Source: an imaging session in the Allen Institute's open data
# Inhibitory cells that prefer front-to-back motion only while the mouse runs

When a mouse runs forward, the world slides across its eye from front to back. In this recording, four parvalbumin (PV) interneurons in two higher visual areas responded almost twice as strongly to that direction as to others, but only while the animal ran. When it stood still, the preference vanished. A fifth cell did the reverse: during running, front-to-back motion suppressed it.

PV cells are often pictured as a uniform brake that follows the average activity around them. The average of the 38 cells here was fairly unselective, as that picture predicts, but many individuals were not. Neighbouring cells disagreed about running, about orderly versus scrambled motion, and about whether a small object should move with its background or against it. All of this comes from one session in one mouse, and several of the clearest effects belong to single cells.

## The cells and what they saw

PV cells are fast-spiking inhibitory neurons that mostly contact the cell bodies of nearby excitatory pyramidal cells. They are known to be broadly tuned, because each collects input from many neighbours. The pooling is not blind, however. A PV cell most strongly inhibits the pyramidal cells that excite it strongly and share its visual preferences (Znamenskiy et al., 2024). Its activity therefore hints at what one local group of excitatory cells is doing.

The mouse, a 19-week-old female, made the calcium indicator GCaMP6s in its PV cells. Labelling was sparse. Two-photon imaging 141 to 279 µm deep, roughly layer 2/3, gave 38 distinct cells once duplicates between imaging planes were removed. Five lay in primary visual cortex (V1), 14 in the lateromedial area (LM), 10 in the posteromedial area (PM) and 9 in the rostrolateral area (RL).

The mouse had no task. It ran for about two thirds of the 69 minutes, averaging 38 cm/s, and stopped often. It first saw small grating patches, full-screen gratings, and grey and black screens. Then came 2,024 one-second displays of bright dots moving on black. The dots filled a small central patch, the wide background, or both, and patch and background could move in different directions. Coherence, the share of dots moving together, was 100%, 60% or occasionally zero. Nothing on the screen depended on the wheel. The name "front-to-back" assumes the usual screen convention for direction.

Every cell had a receptive field, a region of the screen that drove it, typically 30 to 40° across. Signals began to rise about 0.1 s after a stimulus appeared there. The V1 fields lay on or beside the central patch. The LM and RL fields lay towards the front, and the PM fields low and towards the rear, so these three areas saw mainly the background. Wide-field dots excited 36 of the 38 cells. Most were only mildly tuned, with direction typically moving the response up or down by about a quarter.

Responses below are percentages of a cell's average fluorescence, and "points" are differences between such percentages. Responses to wide-field dots are measured against trials with the patch alone.

## Running switches on a direction preference

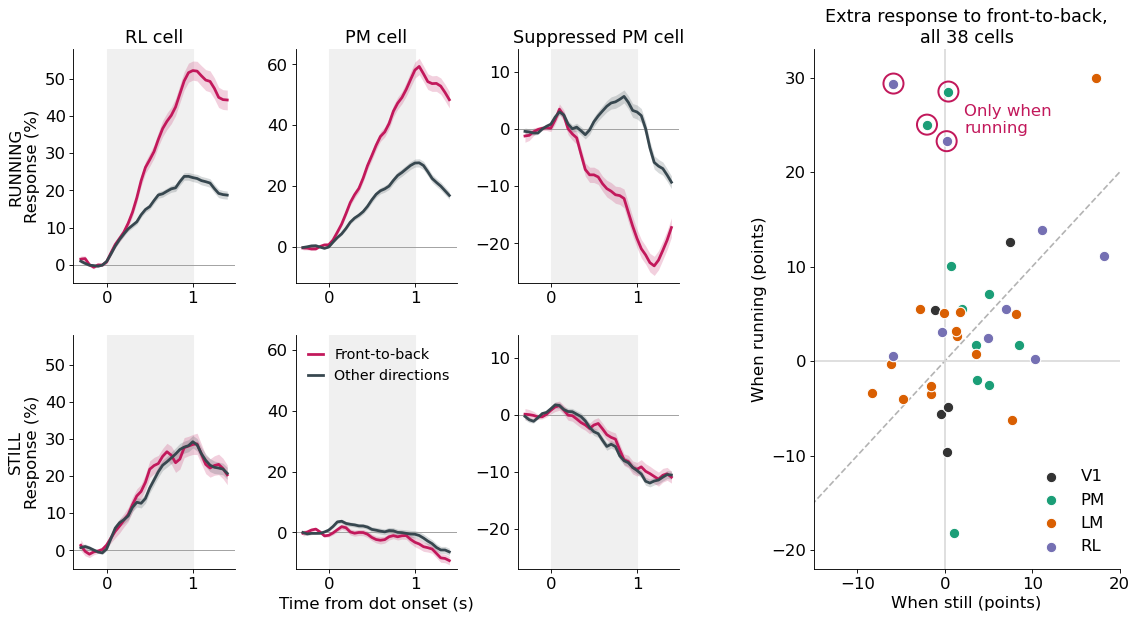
Two PM cells and two RL cells, circled in the right panel, stood apart from the rest. During running they responded on average by 58% to fully coherent front-to-back dots, and by 31% to dots moving up, down or back-to-front. In the still mouse the same stimuli gave 12% and 14%. Each cell's advantage for front-to-back motion was 23 to 29 points during running, and about zero or slightly negative otherwise. These figures rest on 106 running and 50 still presentations of that direction. The same four cells showed the largest switch in each half of the session taken separately.

Running could simply lift a weak preference above firing threshold. That may be enough for the two PM cells, which barely responded in the still animal. It cannot explain the RL cell at the left of the figure. In the still mouse, that cell gave 26% to front-to-back dots and 26% to the other directions. During running, its front-to-back response rose to 45% while the others slipped to 22%. Running added a response to one direction.

The advantage grew from 16 points in slow running to 28 points above 30 cm/s, and then levelled off. It shrank to 11 points when only 60% of the dots moved together. It also arrived late, mainly in the RL pair. The response common to all directions reached a fifth of its final size at 0.16 s, and the front-to-back extra did so at 0.30 s.

Arousal, as judged by the pupil, did not account for it. The advantage was absent in brief pauses between runs (−2 points), yet present in running trials with a slightly smaller pupil (20 points). Differences in gaze and eye movement left it intact, and it was about four times larger in the cell bodies than in the surrounding tissue. The dots also affected the mouse, which slowed by about 9 cm/s during front-to-back motion and kept its pace during back-to-front motion. But upward and downward dots slowed it just as much without producing the extra response.

This was a minority property. Across the other 34 cells, the front-to-back advantage averaged 2 points during running and 3 points in stillness. A few cells favoured that direction in both states, one in LM by 30 points during running and 17 in stillness.

One PM cell was a mirror image of the four. It was the cell most strongly excited by running in the whole sample. During running, front-to-back dots pushed it down by 15%, while other directions raised it by 4%. In the still mouse, all directions lowered it alike, by 7 to 8%. This cell was thus most active when the animal ran and the matching visual flow was missing.

A related signal is known in another class of interneuron. VIP cells in V1 prefer front-to-back gratings, and respond far more during running, although only at low contrast (Millman et al., 2020). VIP cells are thought to release pyramidal cells from inhibition. One guess is that they release a group of pyramidal cells tuned to front-to-back motion, which in turn recruits particular PV cells. Such a loop would fit the delay. The four cells could then damp the visual consequences of running, and the PM pair might inhibit the mirror-image cell nearby. No connections were measured, and the dots never followed the wheel, so the session does not show that these cells compute a prediction.

## PM depends on running far more than LM does

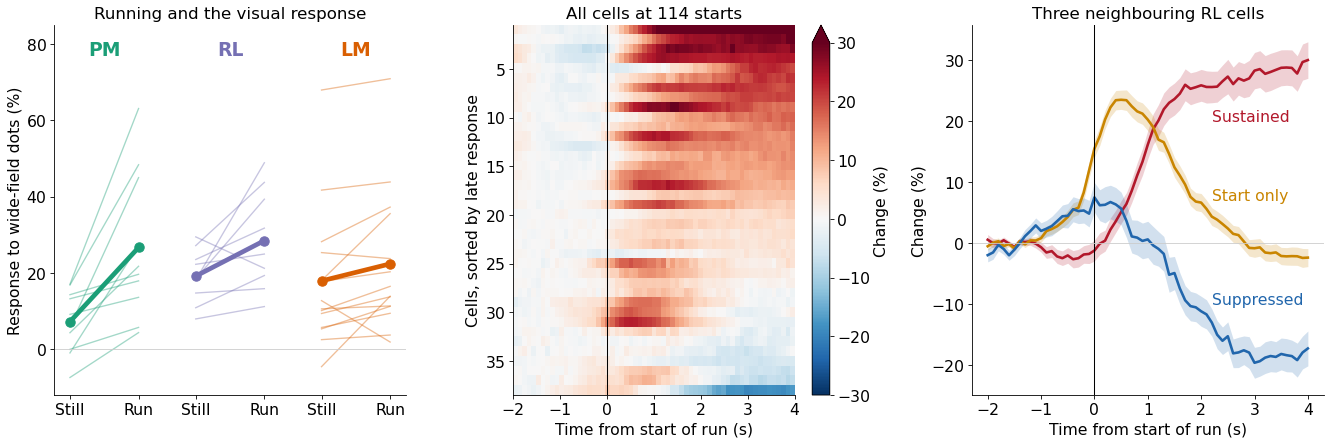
The PM cells responded weakly to dots in a still animal. Their mean response rose from 7% to 27% with running, nearly fourfold, and all ten changed in the same direction (left panel). RL responses grew by about half and LM responses by a quarter. PM was therefore the least responsive of the three areas in the still mouse and on a par with the others during running.

The PM increase appeared in both halves of the session. Among trials with similar pupil size and gaze it was smaller but still large, from 11% to 28%. With small grating patches the gap was narrower: running multiplied responses by 2.4 in PM and 1.6 in LM, and the five V1 cells gained as much as PM.

Running is known to raise PV activity in V1 during visual stimulation (Pakan et al., 2016). What stands out here is how unequal the effect was between areas recorded at the same moment. The PM cells may inherit their gain from local excitatory cells, which were unlabelled and so could not be seen. However, the PM cells also looked at a different part of the world, the lower rear field. A specialisation of that region of visual space would look the same as a specialisation of PM.

## Cells rise together at the start of a run, then part ways

The mouse made 114 clean starts from standstill. In roughly the first second, 31 of the 38 cells became reliably more active and none became less active. The mean rise was 10%. Three to four seconds in, with the mouse at 44 cm/s, the agreement had broken down. Twenty-five cells were raised, nine were indistinguishable from baseline and four were below it (middle panel). Each cell kept its pattern from the earlier starts to the later ones (correlation across cells 0.88).

Three RL cells within about 250 µm of one another show the range (right panel). One climbed to 29% and stayed there. One fell by 19%. The third marked only the start: it was already rising as the wheel began to turn, peaked at about 23% half a second later, and was back at baseline by three seconds.

A rapid eye movement accompanied 88% of starts, but the early rise was just as large in the 14 starts without one. Movement of the tissue may contribute to the weakest changes. It is a poor explanation for the large ones, since most isolated bright specks in the images changed by only a few percent.

Opposite effects of running on different PV cells are known from V1 (Dipoppa et al., 2018). The time courses here suggest two separate influences. A brief, widespread input, perhaps motor or neuromodulatory, may reach most cells at the start. Each cell's local balance of excitation and inhibition would then set its level for the rest of the run.

## Some cells prefer scrambled motion, others coherent motion

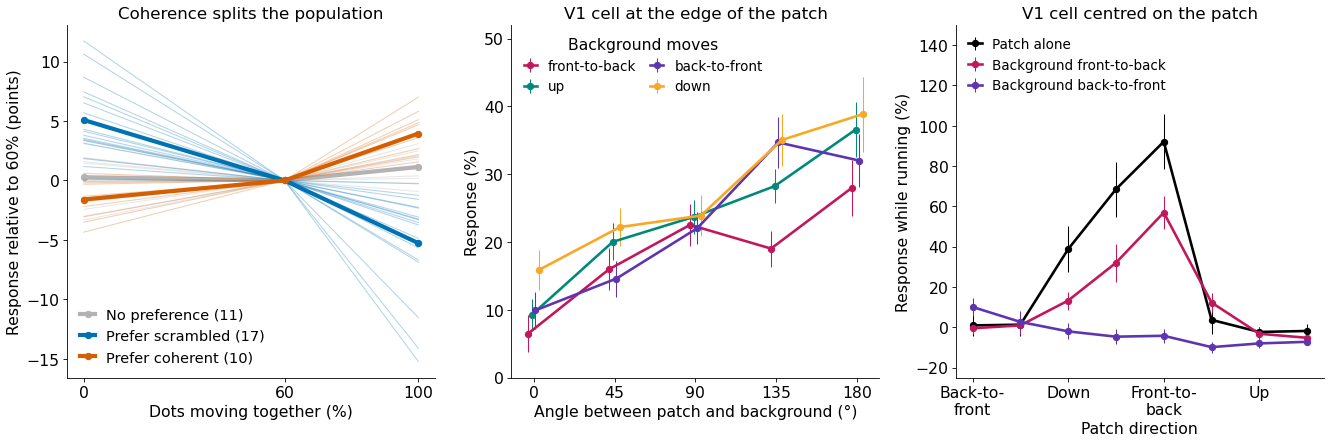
Coherence hardly changed the population's mean response, which was 22%, 20% and 19% at zero, 60% and full coherence. That near-constancy hid opposed preferences (left panel). Averaged over directions, 17 cells responded less as the dots became more orderly, falling from 31% to 26% to 21%. Ten cells responded more, rising from 8% to 10% to 14%. The most extreme cell, in LM, dropped from 63% for scrambled dots to 36% for coherent ones, and was indifferent to their direction overall.

These preferences were stable, correlating at 0.94 between the two halves of the session. The groups were defined by the two higher coherences alone, and the fully scrambled displays continued both trends. Pupil size was nearly the same at all coherences. Neither group was a clear majority, and the balance depended on behaviour. In the still mouse the preference for scrambled dots fell by more than half, leaving 5 cells that reliably favoured them against 12 that favoured coherent dots.

Depth may matter. Of the 25 cells at 141 to 222 µm, 14 preferred scrambled motion and 3 coherent motion. Of the 13 cells near 275 µm, the counts were 3 and 7. Six of those seven came from a single LM plane, so this is only a hint.

Many neurons in mouse visual cortex respond more as motion in their preferred direction becomes coherent (Sit and Goard, 2020). A PV cell that pools all directions could easily do the opposite. Scrambled dots give every direction-tuned input something to respond to, while coherent dots drive one subset and may also engage its surround suppression. Cells that prefer coherence may draw on a narrower set of inputs.

## Two V1 cells read the background in opposite ways

One V1 cell, with a field slightly off the centre of the patch, signalled relative motion (middle panel). With fully coherent dots, it responded by 10% when all moved together, 18% when patch and background differed by 45°, and 34% when they moved in opposite directions. The rise held for each of the four background directions, so the cell was reporting the disagreement between the two motions. At 60% coherence the rise shrank to about 4 points.

Eight other cells, spread across all four areas, had a weaker version of this preference, worth 3 to 7 points. Cells that favoured opposed motion also tended to favour scrambled dots (rank correlation 0.40). Both preferences would follow if their inputs were suppressed by neighbouring motion in the same direction.

A second V1 cell, about 180 µm away, broke that rule (right panel). It was sharply tuned for a PV cell. During running, the patch alone moving front-to-back raised its signal by 92% compared with the opposite directions. With the background moving the same way it gave 57%, an uncertain drop since each figure comes from only 11 to 14 trials. A background moving the opposite way abolished the response (−4%), and upward or downward backgrounds did much the same. The likely cause is a surround that inhibits the cell least for motion in its own preferred direction.

This cell also seemed to need running, since its preferred patch gave only 11% in six still trials. The two other V1 cells centred on the patch likewise preferred front-to-back motion, giving about 30% during running and 3 to 6% in stillness. The counts are small, but they suggest that the effect seen in PM and RL also exists in V1.

## Some cells fluctuate in tight pairs, and one keeps to itself

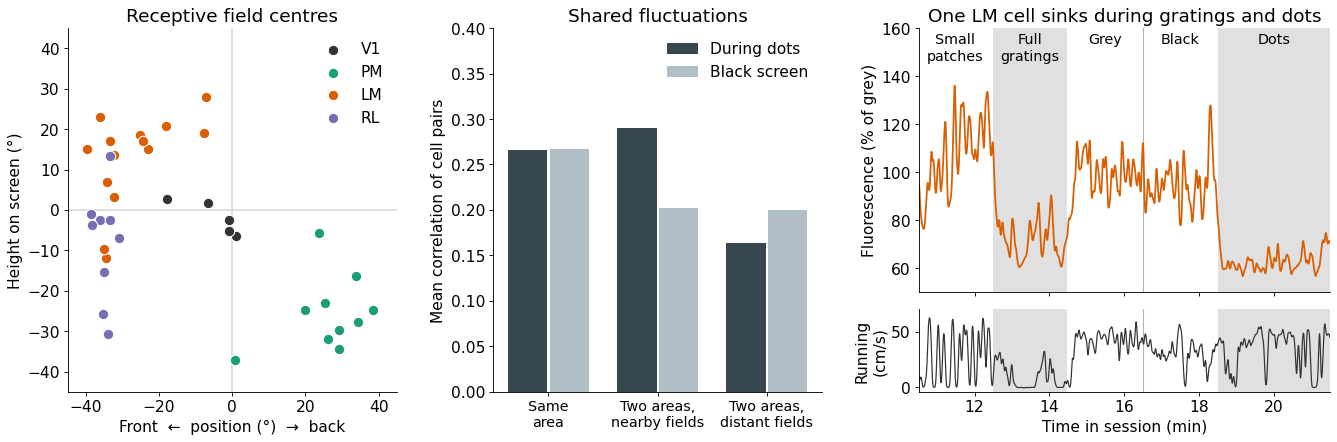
Beyond what the stimulus type, running and the eyes explained, the cells still rose and fell together. The average pair correlated at 0.20, and one common fluctuation carried 24% of the remaining variance.

During the dots, looking at the same place (left panel) counted as much as sitting in the same area (middle panel). Pairs within an area correlated at 0.27. Pairs in different areas reached 0.29 if their fields lay within 15° of each other, as happened almost only between LM and RL, and 0.16 if they were at least 30° apart. On the black screen the last two values were both 0.20. The extra coupling between areas may therefore come from cells seeing the same individual dots.

Certain partnerships needed no stimulus. The tightest pair, two PM cells 210 µm apart, correlated at 0.75 both during dots and on the black screen. One LM cell and one RL cell held 0.58 and 0.53. The four front-to-back cells formed two local pairs, at 0.64 in PM and 0.46 in RL, but apart from their shared preference the two pairs were nearly independent during the dots. At the other extreme, one clearly responsive PM cell had an average correlation of about 0.05 with the rest, against 0.21 for a typical cell.

Tight pairs probably share a group of excitatory inputs, as the selective wiring of PV cells would predict. Within an area, electrical synapses between PV cells could add to this.

## One cell sinks during long stretches of motion

At similar running speeds, 32 of the 38 cells were brighter in the first minutes of dots than on the grey screen, and the typical cell was 30% brighter. One deep LM cell did the opposite (right panel). It stayed active on grey and black screens and among small patches. It fell by 24% during full-screen gratings, comparing only periods of running because the mouse ran much less then, and recovered afterwards. It was 36% down in the first minutes of dots and remained low for the following 50 minutes.

This was not a direct response to each large stimulus. A single wide-field display of dots slightly excited the cell, by 3%. The fall and the recovery each took roughly ten seconds, and the second fall began a few seconds before the dots did. A slow build-up of inhibition from other interneurons, or a change in the animal's state, would fit better than ordinary surround suppression.

The mirror-image PM cell also fell, by 57% during gratings and 35% during dots. Its case is less clean, because the black screen lowered it as much as the dots did. Each of these screens was shown only once.

## What this adds up to

In this mouse, the mean PV signal mostly reported that something was moving and that the animal was running. Individual cells carried much more specific signals, many of which cancelled in the mean. The most striking combined the animal's own movement with the visual motion that such movement normally causes. Recording these cells while the visual flow is tied to the wheel, and then briefly broken, would test whether they help the cortex discount self-generated motion.

